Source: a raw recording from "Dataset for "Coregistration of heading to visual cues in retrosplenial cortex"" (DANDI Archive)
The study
The authors image calcium activity in posterior dysgranular retrosplenial cortex of awake, head-fixed mice inside a round, air-floated chamber with visual cues on its wall, and ask how this cortex aligns the sense of heading with visual landmarks. Across the collection a motor turns the chamber, the mouse moves it with its paws, or the mouse itself is turned; local excitatory neurons or incoming axons are imaged.

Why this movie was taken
It is one of many recordings, not chosen for what it shows, and may be uneventful. A motor turns wall and floor around female mouse SKKS089 (first rotation block, lit according to the protocol). Excitatory neurons express GCaMP6s (Slc17a7-Cre transgenic; brighter when calcium rises from firing). One two-photon fluorescence panel, 480 by 480 pixels, 1.63 µm per pixel (about 780 µm across). 150 frames, 0 to 59.6 s, 0.4 s apart, each an average of 4 raw frames (timing assumes 10 raw frames/s as in the paper; the file states about 20). Heading starts at 165 degrees; full turns end at 18.6, 37.4 and 56.2 s. Cue positions were not recorded. Sideways motion was corrected, focus shifts remain; lightly smoothed, fixed contrast, gamma 0.85. The excerpt covers raw frames 473-1072 of 7550; orientation may be rotated or mirrored.

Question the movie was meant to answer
Does the activity of individual neurons change as the chamber turns, and is any change related to heading or repeated from turn to turn?

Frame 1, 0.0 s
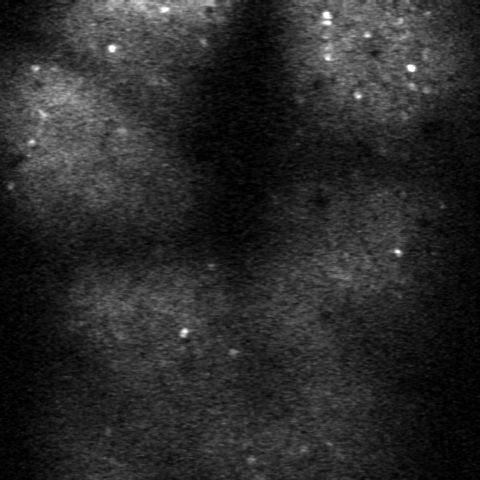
The excitatory neurons of this dysgranular retrosplenial cortex receive visual input and heading signals from the wider head-direction network, a convergence thought to help anchor the sense of direction to landmarks. Here the mouse's head stays fixed while a motor carries the cues around it, so the visual scene rotates without matching vestibular input. A neuron tuned to one scene direction should fire once per turn, roughly every 19 s. Firing opens calcium channels, and GCaMP6s brightens as it binds the calcium, then fades over a second or more, blurring each burst across perhaps 20 to 40 degrees of rotation.

At 165 degrees, activity looks sparse: about a dozen bright, soma-sized spots, several of them clustered in one upper patch, stand out from a dim haze that is probably neuropil plus out-of-focus cells. Most excitatory neurons are too dim to separate from it, as expected at low resting calcium. The broad dark bands between patches are probably shadows of overlying blood vessels, whose haemoglobin absorbs light; the widest may be a large vein near the midline. Neurons beneath them could be active yet unseen. One frame cannot tell a firing neuron from one that is persistently bright through high indicator expression, so tuning remains open.

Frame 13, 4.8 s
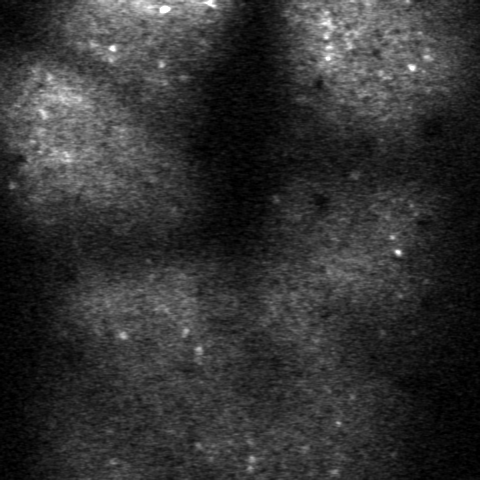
Different neurons take over the activity as the scene sweeps through roughly its first quarter turn. Several somata bright at the start fade over different times: two on the far-left patch within about two seconds, another in the upper cluster over several seconds, and one in the lower-left patch mainly near the end. Near that last cell, two others brighten from about 3 to 4.8 s, and a cell beside the left patch peaks near 1.6 s before fading. This staggered turnover suggests brief bursts in separate neurons, with calcium being cleared and released from GCaMP6s afterwards, and makes steady high expression unlikely for these cells. Even the right-hand-patch cell that looks steady is active: it sinks to about half its starting signal by 2 s, then more than doubles in one step at 3.6 s.

The haze also rises, by just over a tenth and about equally in every patch, probably from summed dendritic and axonal calcium, perhaps with arousal, though a focus shift could contribute. Heading tuning would require the same neurons to return around 18.6 to 23 s.

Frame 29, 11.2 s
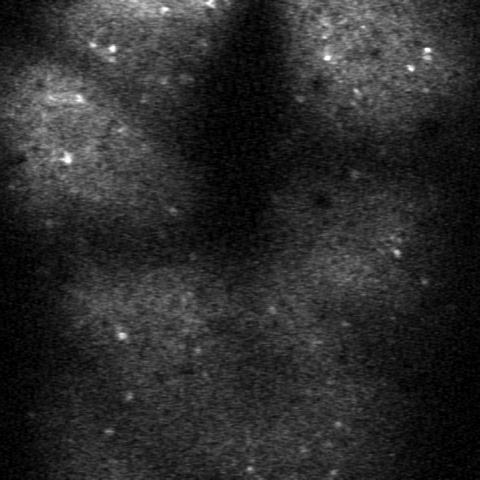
Activity keeps passing between neurons as the scene moves from about a quarter to three-fifths of a turn. In the left patch, one soma that has been bright since the start stays active to about 8 s and has largely faded by 10 s. Its neighbour below, dim until 8.8 s, then rises sharply, peaks near 10 s and is still bright at 11.2 s, as expected if a spike burst loads GCaMP6s quickly and calcium clears more slowly. In the lower-left patch, the cell that had faded by 4.8 s jumps up again at 5.2 s and then decays; a neighbour decays from about 8 s, while a third, dim at the start, keeps climbing and is the brightest there by 10 s.

The first of these has two active periods within a few seconds, and the left-patch cell is active for almost half a turn. Neither fits a single narrow heading preference.

Several cells step up together at 5.2 s, when the haze peaks in every patch; by 11.2 s the haze is about a fifth weaker, so shared neuropil activity may have risen and fallen, though focus could contribute. If heading-tuned, the two left-patch cells should return before about 27 s and near 29 s.

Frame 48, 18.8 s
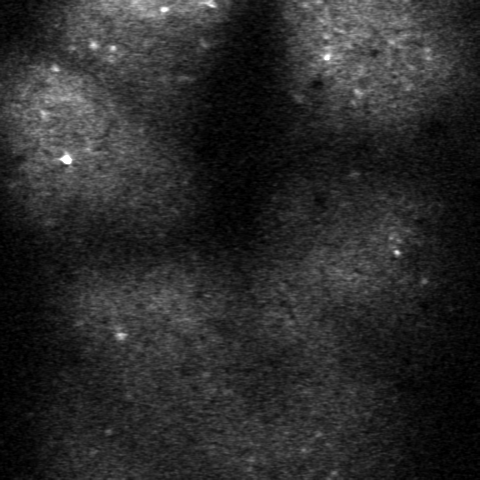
One left-patch neuron now keeps firing instead of giving a single burst. The soma that first peaked near 10 s is dim at 12.4 s, bright again at 13.6 s, then climbs from 15.2 s to its strongest level by 17.6-18.8 s, probably as repeated spiking adds calcium faster than the cell clears it. The chamber is back at its starting heading, where this neuron was dim a turn ago, so scene direction alone does not explain its activity; the single narrow preference implied by the predicted return near 29 s looks unlikely. Arousal, movement or slow network state could be driving it.

The soma higher in the patch that had been active until about 8 s returns at 13.6 s, peaks again at 16.4 s and is fading at 18.8 s. Being active at the start and again late in the same turn, it has no single narrow heading preference either. Another soma at the patch's top edge appears at 12 s and peaks near 17.6 s. A pair in the upper-right patch and the lower-left cell also weaken after 13.6 s. Many cells dip together at about 15.2 s, so a focus shift may exaggerate some changes. Turn-to-turn repetition can only be tested from here.

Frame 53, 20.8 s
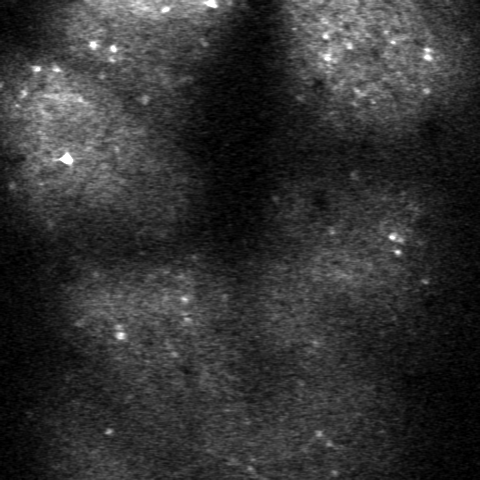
Many excitatory neurons now become active almost together, in contrast to the earlier passing of activity from cell to cell. Recruitment starts gradually: one soma of the right-hand patch and another at the top edge of the left patch brighten from about 19.2-20 s. Between 20.4 and 20.8 s it spreads abruptly: about a quarter of the clearly active cells, including several upper-right somata, lower-left cells and the upper cluster, gain signal within 0.4 s, and the haze rises by about a fifth in every patch. Such breadth suggests a shared drive, probably arousal, movement or a common visual input, more than separate narrow heading preferences. A focus shift could contribute, since so many cells change within one frame.

The sustained left-patch neuron stays very bright, and a short process, probably a proximal dendrite, shows beside its soma. An upper-right soma fades until 20 s, so not every cell joins early.

A cell beside the left patch emerges from 19.6 s, but it lies tens of micrometres from the one that peaked near 1.6 s, which stays dim. The early sequence has therefore not repeated at this heading.

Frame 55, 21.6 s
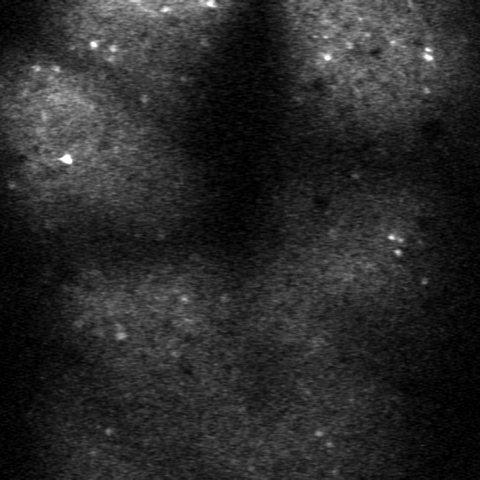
The broad activation recedes over the next second, at a pace that calcium clearance could set. By 21.6 s many upper-right somata, the lower-left cells and the pair at the top edge of the left patch have dimmed, and the haze has fallen by about a fifth in every patch. The recruited cells typically keep about three-quarters of their gain after 0.4 s and about half after 0.8 s. In other cortical recordings, GCaMP6s signals have fallen by half in roughly 0.4 to 0.7 s after firing (PMC4177405), so a brief shared burst that ends soon after 20.8 s fits without needing the tissue to move, although a depth shift is not excluded.

Some cells escape the decline: the sustained left-patch neuron stays very bright, one upper-right soma persists, and the upper-right pair holds its signal. Continued firing is likely there.

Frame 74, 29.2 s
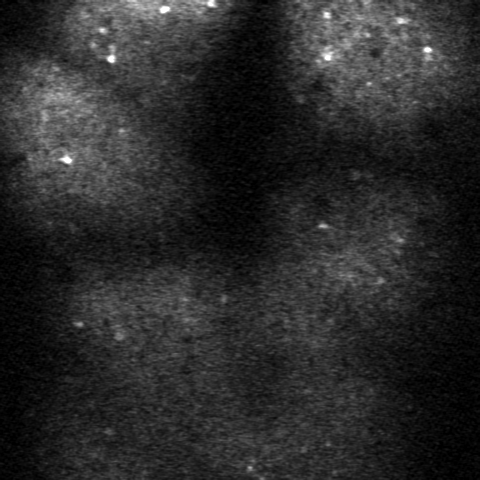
Activity again passes between individual excitatory neurons as the scene moves from about one-sixth to just over half of the second turn. In the upper-right patch, one soma switches on by 23.6-24 s, stays strong to about 27 s and is weaker at 29.2 s, while another joins by 28 s. At the top edge of the left patch, a soma peaks near 24.8 s and has faded by 28.8 s. In the right-hand patch the bright trio fades over several seconds, probably as firing subsides and calcium clears, and a separate cell nearby emerges by 28 s. These staggered, cell-specific changes resemble the first turn more than the abrupt event at 20.8 s.

The sustained left-patch neuron dims sharply at 24.0 s and is fully bright again at 24.4 s. A brief depth shift explains this dip better than a pause in firing. Its signal at 29 s is no evidence of tuning, because the cell was already bright well before. The soma above it that was active for the first 8 s of the movie gives only weak signals at the same headings now, which argues against reliable scene tuning, although depth changes could hide it.

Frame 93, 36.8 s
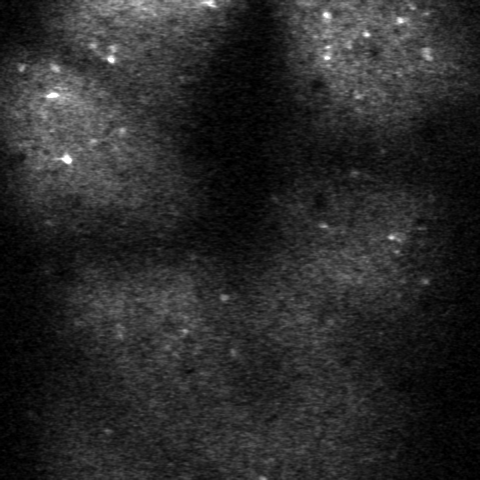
One left-patch neuron switches on late in the second turn, but without a counterpart in the first. A soma above the sustained cell, dim at 29.2 s, appears by 30.4 s and is still strong at 36.8 s. It lies about 33 µm from the soma that was bright at 13.6 and 16.4 s, so it is a different cell, and it was near its resting level at these headings one turn ago. A slow change in state, or firing unrelated to the scene, fits this better than a fixed heading preference. The sustained neuron below stays active, except for dips at 32.0 and 33.6 s, when other cells brighten: a soma just above and beside it first appears at 30.8-32 s. Such exchanges suggest small depth shifts.

Elsewhere, neighbours fire in succession. A lower soma of the upper-right patch is bright near 31-32 s and fades, and another follows at 34.4-35.6 s. In the right-hand patch, one cell is bright from about 30 to 33 s, then an adjacent pair takes over. Many cells across patches stand out together at 32.4 and 34.0-34.4 s but fade by 35.6 s, from shared input or a depth shift.

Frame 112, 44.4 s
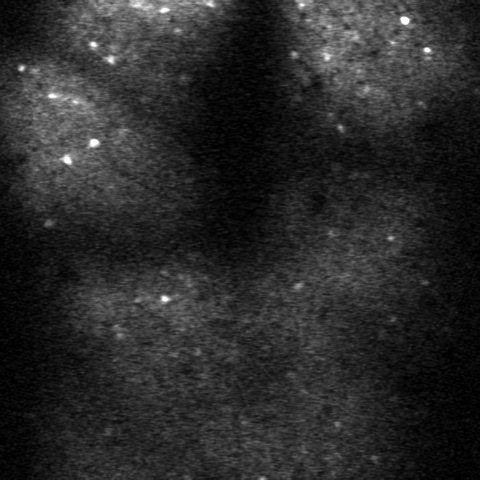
A third left-patch neuron becomes strongly active, in two bouts rather than one. The soma just above and beside the sustained cell, faint at 36.8 s, brightens by 38 s, weakens at 40.8 s, then rises to its strongest by 43.2 s and stays bright, probably as renewed spiking reloads GCaMP6s. Two bouts within two-fifths of a turn do not suggest one narrow preference. It lies almost 100 µm from the left-patch soma that was active for the first 8 s, so it is not a return of that cell.

The soma higher in the patch that switched on at 30.4 s fades irregularly between 38 and 42 s and partly returns at 44.4 s. It has now been active, on and off, for about three-quarters of a turn, too broad for a narrow heading preference; a tuned cell should also repeat its stronger period around 49-57 s. A close neighbour about 40 µm away begins to brighten at 44 s. The sustained cell continues.

Many cells across patches brighten together at 40.0 s and fade again within seconds, much as at 20.8 s but at a different heading. Two upper-right somata and one lower-left soma are strong at 44.4 s. Several unfamiliar spots also appear then in separate patches, so a depth shift probably contributes to those.

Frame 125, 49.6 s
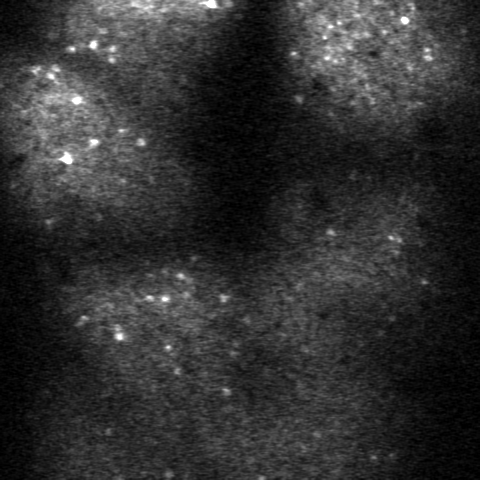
Many excitatory neurons brighten together again by 49.6 s, as they did near 45.2 s, but tissue movement in depth probably explains part of it. Two sets of cells trade places across separate patches. The third left-patch cell and the main lower-left soma are strong at 44.4 s, weaker at 46-47.2 s, then recover by 48-48.8 s. The sustained neuron and a second lower-left soma are bright at 45.2-46 s, faint by 48-48.8 s, then strong again. Such opposite, repeated changes fit small focus shifts better than competing activity, so the third cell's two bouts, which I attributed to renewed spiking, may be partly depth.

The bright soma high in the left patch at 49.6 s is not the one that switched on at 30.4 s but its neighbour about 40 µm away, which was near resting level through the second turn. The earlier cell shows only a weaker flicker at 48.8-49.2 s. The broad rises at 20.8 and 49.6 s occur at different headings (about one-eighth and two-thirds of a turn), arguing against a common scene trigger; arousal or movement, with real firing in some cells, remains possible.

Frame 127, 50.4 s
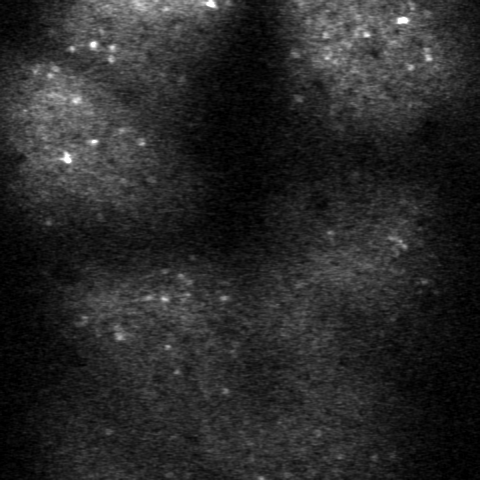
The broad activation fades within 0.8 s, much as the one at 20.8 s did: the recruited cells lose about half their gain and the haze falls by about a fifth in every patch. The main lower-left somata and the group at the top edge of the left patch all weaken. Falling calcium after a brief shared burst could explain this, but the sustained left-patch neuron, still very bright, now shows a short process on a different side of its soma, so a depth shift may contribute again.

In the right-hand patch the pair dims while a third spot, dark until now, appears beside it in the same row at 50.4 s, probably a separate neuron starting to fire. Two upper-right cells stand out from 50.0 s while others nearby dim, from new firing or depth.

The soma high in the left patch fades with its neighbours. It had been silent at these headings in the second turn, so nothing here supports heading tuning.

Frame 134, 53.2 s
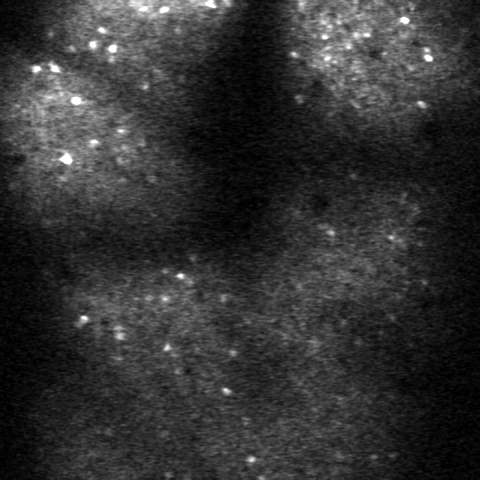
Many excitatory neurons regain signal together after about two dim seconds, in the broadest rise so far. From 52.4 to 53.2 s the pair at the top edge of the left patch, the upper cluster, several upper-right somata and scattered lower-left cells brighten, and the haze rises by a fifth. Many of these are the same cells that rose at 40.0, 45.2 and 49.6 s. That could be a recurring shared drive from arousal or movement, or the tissue returning to the same focal depth. The sustained neuron and the third left-patch cell again change in opposite directions: the third is strongest at 51.2 s while the sustained cell is weak, then the balance reverses, which favours some depth change. In the right-hand patch the neuron that lit up at 50.4 s peaks near 51 s and decays over about two seconds, as calcium clears, while one of the earlier pair returns.

The soma high in the left patch, faint until 52.0 s, reappears at 52.4 s and is strong by 53.2 s. It is the cell that first became active at 44 s, not the one active late in the second turn, which stays dim here even though its test window is open. No heading preference is repeated in either.

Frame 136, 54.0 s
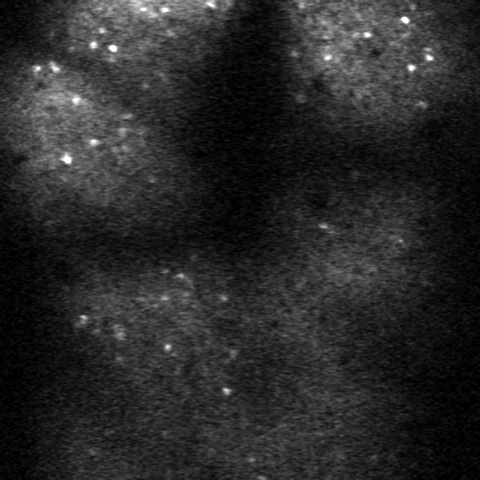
The recovery of 53.2 s is already giving way: many cells dim together at 53.6-54.0 s, and few brighten. The pair at the top edge of the left patch and several lower-left somata weaken within 0.8 s, and the haze falls by about a fifth in every patch. Calcium clearance after a brief shared burst could produce a fall of this speed, and tissue slipping in depth could add to it. In the right-hand patch, the compact spot dims while a close neighbour becomes the brighter of the two.

Against this decline, one upper-right soma appears by 53.6 s and is strong at 54.0 s, while two others nearby gain or hold signal. New firing is likely, but a shift could reveal them too. The sustained neuron stays bright.

The soma high in the left patch that was strong at 53.2 s dips at 54.0 s with the others. Because this cell was silent late in the second turn, its activity now cannot be counted as a repeat.

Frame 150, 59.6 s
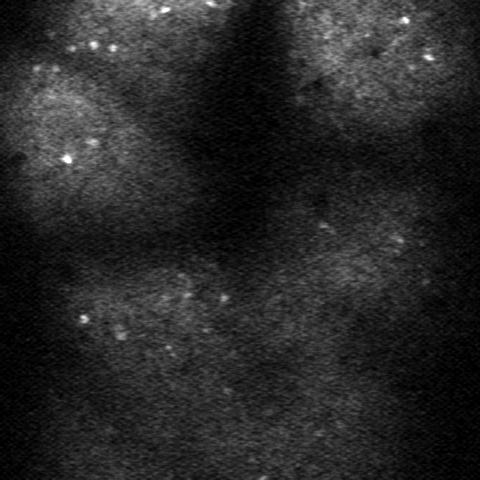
The last seconds give no turn-to-turn repetition in the high left-patch somata. The one active in this turn is strong again at 54.8-56.0 s, so its dip at 54.0 s was brief; it then weakens by 56.8 s and stays faint as the fourth turn begins. The neighbour that was bright from 30.4 to 38 s stays weak through the matching headings. Separate cells in about the same part of the patch were thus active late in the first, second and third turns, which is not heading tuning of any one of them.

Most other changes look shared. Upper-right and lower-left somata brighten at 54.8 s, dim by 56.0-57.6 s, and many return together at 58.4-58.8 s. The sustained neuron fades almost completely by 58.0 s while the third left-patch cell is at its strongest, then recovers within one step at 58.4 s. At 56.8 s a thin process, probably a dendrite, appears between those two, supporting movement in depth. The signal added at 54.8 s is nearly gone after 0.8 s, quicker than after 20.8 s, which also favours some depth change. Overall, individual activity clearly varies, but no cell shows convincing repetition at the same heading.

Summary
Excitatory neurons in this cortex receive visual and heading signals; when they fire, calcium enters and GCaMP6s brightens, then fades over a second or so. In the first turn (0-18.6 s), sparse activity passed between neurons over seconds. One left-patch neuron peaked near 10 s, dimmed, and was bright again from 13.6 s. It remained the most persistent cell to the end, with dips that probably reflect depth changes. Many cells brightened together at 20.8 s, with haze rising about a fifth in every patch, and lost half their gain within 0.8 s, as calcium clearance would allow. Staggered, cell-specific activity then resumed, but broad rises returned at 32.4, 34.0, 40.0, 45.2, 49.6, 53.2, 54.8 and 58.4 s, recruiting largely overlapping cells in most of them. Shared drive from arousal or movement could explain them; opposite changes in neighbouring cells and processes coming into view show that tissue movement in depth probably contributes. Three separate neurons high in the left patch were each active in a different turn.

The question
The movie answers this partly. Individual neurons clearly changed activity as the chamber turned: the left-patch cells at 6-10 s and the upper-right cells at 24-36 s fired in succession. Repetition was not shown. Across 122 active cells, activity at matching headings in the three turns agreed no better than chance: about 5 to 7% of cells passed a test that 5% should pass by accident, although a clear once-per-turn signal added to such cells was detected about 70% of the time. The cells active high in the left patch late in each turn were different neurons, 33 to 58 µm apart. The nearest to repetition is a soma at the top edge of that patch, strongest near 17.6, 34.4 and 53.2 s, but it also rose at other headings and with the broad rises, and a few such cells are expected by chance. Three turns and focus shifts leave weak tuning possible.

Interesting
1. One left-patch neuron stayed active for most of 45 s, across changing headings. It could carry a slow state signal, or be a cell with poor calcium clearance. I am confident of the persistence but not the cause. Following it through the full recording, alongside pupil and paw movement and in a stationary chamber, would help separate these.

2. The active set differed between visits to nearly the same heading (0, 18.8, 36.8 s), and was about as similar as at any moments that far apart, yet an upper-right cell bright at 0 s was bright again at 36.8 s. This could reflect changing arousal, adaptation to rotation, or slow drift in depth. I have moderate confidence in the difference and low confidence in a neural cause. Comparing many turns after excluding depth-shifted frames would test it.

3. Broad brightenings recurred at different headings, mostly with overlapping cells. Mouse movement could both shift the tissue and recruit neurons. Smaller haze pulses occur in three other rotation recordings, so they are not special to this one. The recurrence is clear; the balance of shared firing and depth change is uncertain. A calcium-insensitive marker or volumetric imaging, with body-movement video, could separate them.

